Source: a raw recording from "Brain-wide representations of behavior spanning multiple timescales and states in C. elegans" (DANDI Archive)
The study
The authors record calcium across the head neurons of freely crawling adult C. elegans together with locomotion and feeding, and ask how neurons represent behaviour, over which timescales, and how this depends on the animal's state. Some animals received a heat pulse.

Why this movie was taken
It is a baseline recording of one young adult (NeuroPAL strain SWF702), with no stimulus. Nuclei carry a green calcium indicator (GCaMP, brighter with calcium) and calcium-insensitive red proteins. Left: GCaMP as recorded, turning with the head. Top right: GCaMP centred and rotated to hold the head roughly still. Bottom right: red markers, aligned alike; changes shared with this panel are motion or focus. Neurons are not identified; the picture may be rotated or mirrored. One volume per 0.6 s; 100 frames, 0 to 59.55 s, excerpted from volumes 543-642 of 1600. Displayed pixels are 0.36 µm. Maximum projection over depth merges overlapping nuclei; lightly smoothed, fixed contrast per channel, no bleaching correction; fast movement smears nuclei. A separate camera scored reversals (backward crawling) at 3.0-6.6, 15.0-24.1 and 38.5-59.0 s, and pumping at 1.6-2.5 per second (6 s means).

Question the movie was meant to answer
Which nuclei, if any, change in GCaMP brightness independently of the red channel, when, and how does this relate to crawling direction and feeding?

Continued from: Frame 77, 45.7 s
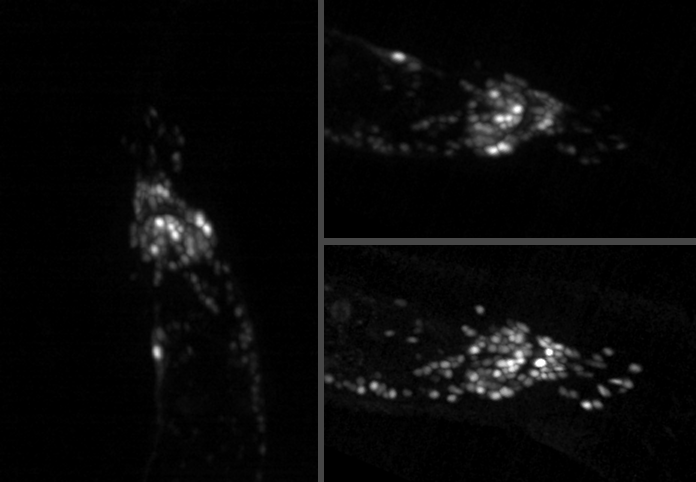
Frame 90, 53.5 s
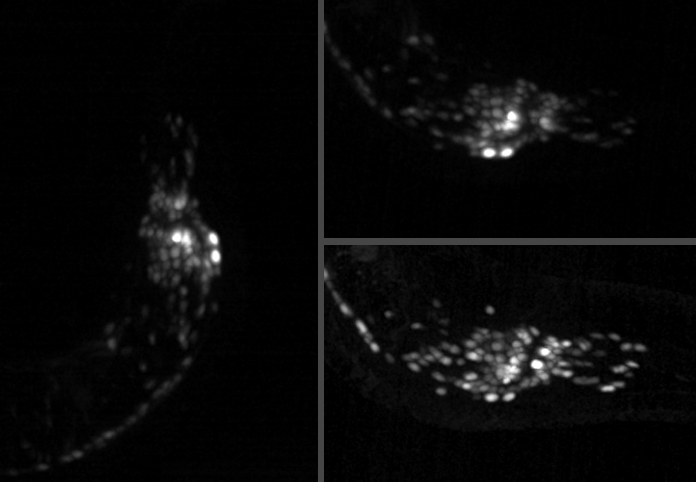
The reversal continues, and the head now holds two kinds of calcium signal: one sustained with backward crawling, one brief. The cord-side pair stays intense throughout, both nuclei clearly separate, with no comparable excess over neighbours in the red markers. Meanwhile the cord lies outside the neck's curve at 46.9 to 48.1 s, inside at 49.3 s, and outside again by 53.5 s, roughly one backward body wave. High signal through this cycle further favours a reversal-state neuron such as AIB over a posture signal, and makes a purely turn-triggered RIV less likely, though clipping hides modulation. Two or three central ganglion nuclei beside the neuropil also stay high, the brightest reaching the display limit, with red signal much as before the reversal, consistent with reversal interneurons.

The lone cell behind the ganglion declines steadily: about half its peak by 48.1 s, a third by 52.3 s and faint by 53.5 s. It fades through both directions of bend, so decaying calcium explains this better than movement out of focus. A transient of several seconds within an unbroken reversal, following the probable intestinal pulse, suggests a separate process, consistent with the head mesodermal cell in a defecation cycle. Nose-side nuclei show no feeding signal.

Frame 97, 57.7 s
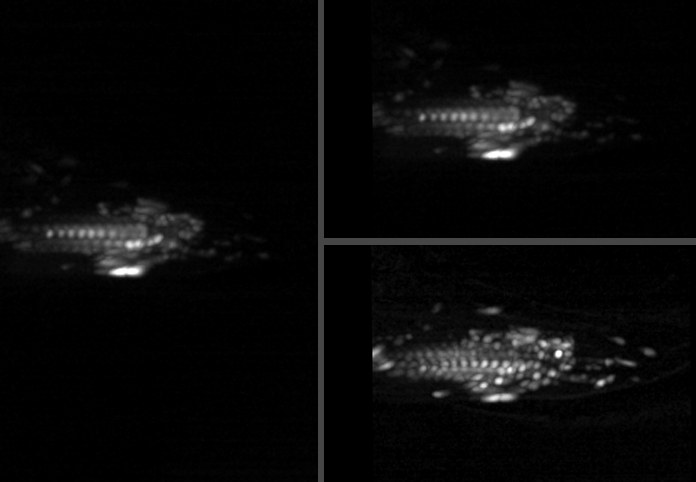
The worm is still backing up, about 1.3 s before this reversal's scored end, and its reversal-related calcium stays high. The cord-side pair remains the brightest in GCaMP from 53.5 to 57.1 s, although its red signal is not exceptional. A short chain of central ganglion nuclei beside the neuropil also stays bright, the leading one about twice its level at the reversal's onset; the red markers are strong there too but have risen much less, so these are probably active reversal interneurons. Nearly 20 s of sustained signal fits a reversal-state neuron such as AIB better than a brief turn command, though clipping hides any ramp towards the end.

The head turns by roughly a right angle as the neck's curve flattens, probably because the retreating worm draws its head back along its own bend. At 57.7 s the regularly spaced row is repeated images of a few nuclei displaced between depth slices, present in both channels, not newly active cord neurons. The pair is merged there but still bright, so no decay has begun. The lone cell behind the ganglion does not reactivate, and nose-side nuclei show no feeding signal.

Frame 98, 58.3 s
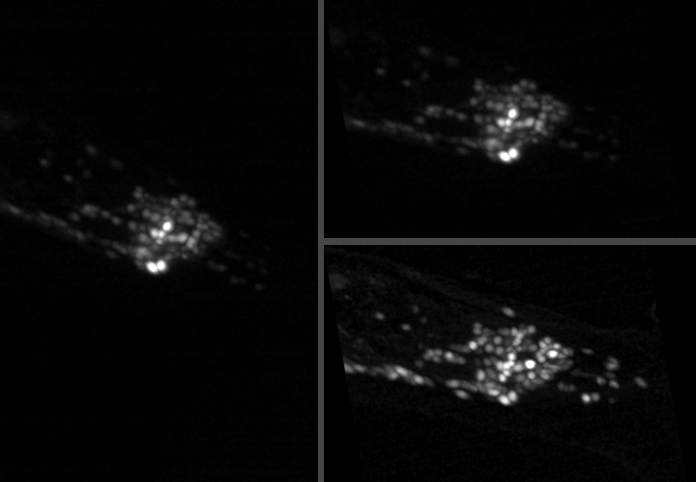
The worm is in the last second of its third scored reversal, and reversal-related calcium is still high in two places. The cord-side pair, merged at 57.7 s, resolves again into two neighbouring nuclei, both the brightest in GCaMP. Their red signal is clear but matched by many other nuclei, so calcium has probably not begun to fall, although clipping could hide a small decline. This supports a reversal-state neuron such as AIB, if the cord is ventral; the switch to forward crawling should bring the slow decay seen after the second reversal.

One central ganglion nucleus now clearly outshines its neighbours, with a smaller bright group beside it. The brightest red nucleus, slightly noseward, is ordinary in GCaMP, so expression alone is a weaker explanation and AVA, AVE or RIM activity is more likely. Its apparent jump is probably recovery from smear, which had spread its light along the repeated row at 57.7 s.

The neck is nearly straight. Cord and nose-side nuclei stay dim in GCaMP, giving no motor or feeding signal.

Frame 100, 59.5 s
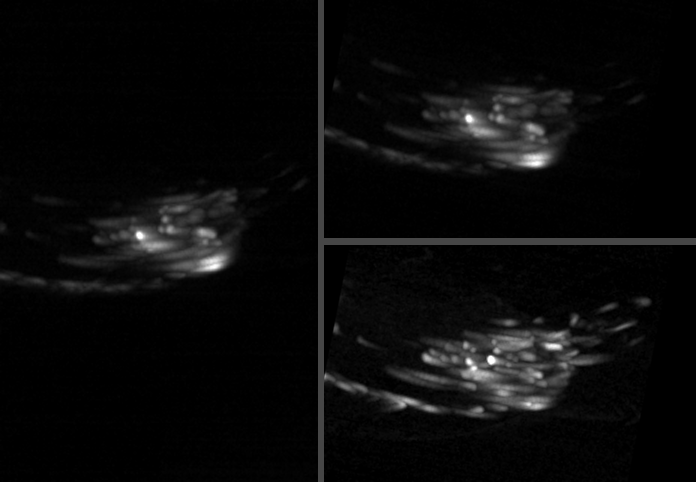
The worm reaches the scored end of its reversal at 59.0 s, and the reversal-related neurons are still loaded with calcium. At 58.9 s the cord-side pair remains separate and intense in GCaMP. By 59.5 s rapid movement, perhaps the switch itself or a stage correction, draws it into a streak that is still among the brightest, so any first decay cannot be judged.

The central ganglion neuron stays sharp at 59.5 s and far outshines the brightest red nucleus just noseward, which is also sharp. This strengthens the case for real calcium there, fitting AVA, AVE or RIM.

The head swings away from the cord side in both channels, unlike the cord-side bends after the earlier reversals. High pair activity therefore does not dictate an immediate cord-side turn, which favours AIB over RIV if the cord is ventral, though a later turn is possible. The recording ends before the expected decay, and nose-side nuclei never gave a readable feeding signal.

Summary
The worm's head ganglia, packed around the nerve ring, set crawling direction and shape body bends. As it alternated between forward crawling and three scored reversals, most nuclei kept fairly even calcium, but a small set followed backward crawling. Two neighbouring nuclei on the cord-side edge of the ganglion rose within about 2 s of each reversal's onset: modestly in the first (peak near 6.0 s), strongly through the second (15.0-24.1 s), then decaying towards neighbouring levels by 34.9 s, and again from about 40.3 s to the end of the third (38.5-59.0 s). A group of central nuclei beside the neuropil did the same in the second and third reversals. Because the signals persisted while the neck bend inverted repeatedly, they follow backing better than posture. If the cord is ventral, AIB is my leading guess for the pair, with AVA, AVE or RIM among the central cells; RIV is not excluded. A separate sequence ran outside the brain: two large bodies behind the head, probably intestinal nuclei, pulsed at 39.1-41.5 s, and a lone cell behind the ganglion flashed from 43.3 s and was faint by 53.5 s.

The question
Partly answered. The cord-side pair changes independently of the red markers and tracks reversals, near neighbouring levels at 34.9-37.3 s during forward crawling; overlap inflates it at 28.9 and 42.7 s. Central nuclei about double in the second and third reversals while red changes much less; their brightness at 28.9 s is the decay of the second, not forward activity. The large bodies and the lone cell change without red but follow no reversal end. One nucleus on the neuropil rim away from the cord peaked at 11.4 s, during forward crawling with a cord-side bend; it is the only candidate forward- or bend-related cell. Feeding is unanswered: nose-side nuclei stayed dim, sampling cannot resolve single pumps, and no slower change was readable. Three reversals show association, not cause.

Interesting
1. The pair and central cells outlast and scale with reversals: modest after 3.6 s of backing, clipped in the longer ones, the excess then halving about every 3 to 4 s. The pattern is fairly sure; persistence could be neural or slow GCaMP. AIB ramps during reversals in other work (PMC7338056). Test with NeuroPAL identification, unclipped GCaMP/red ratios, deconvolution across all 1600 volumes, and silencing.

2. The large bodies' pulse precedes the lone cell's by 3 to 4 s. In other work an intestinal calcium wave is followed about 3 s later by a spike in the head mesodermal cell, every 50 s (PMC10349088). The two rises are likely real, since red did not change; identities are guesses from order, size and shape, and only one event occurred. Look for repeats about every 50 s, score anterior contractions, and use cell-specific markers.

3. The rim nucleus away from the cord lost about a third of its GCaMP between 11.4 and 14.4 s without a red change. It might signal a head bend or forward crawling. Low confidence, from one event in a crowded projection. Test by tracking it in the original depth slices.

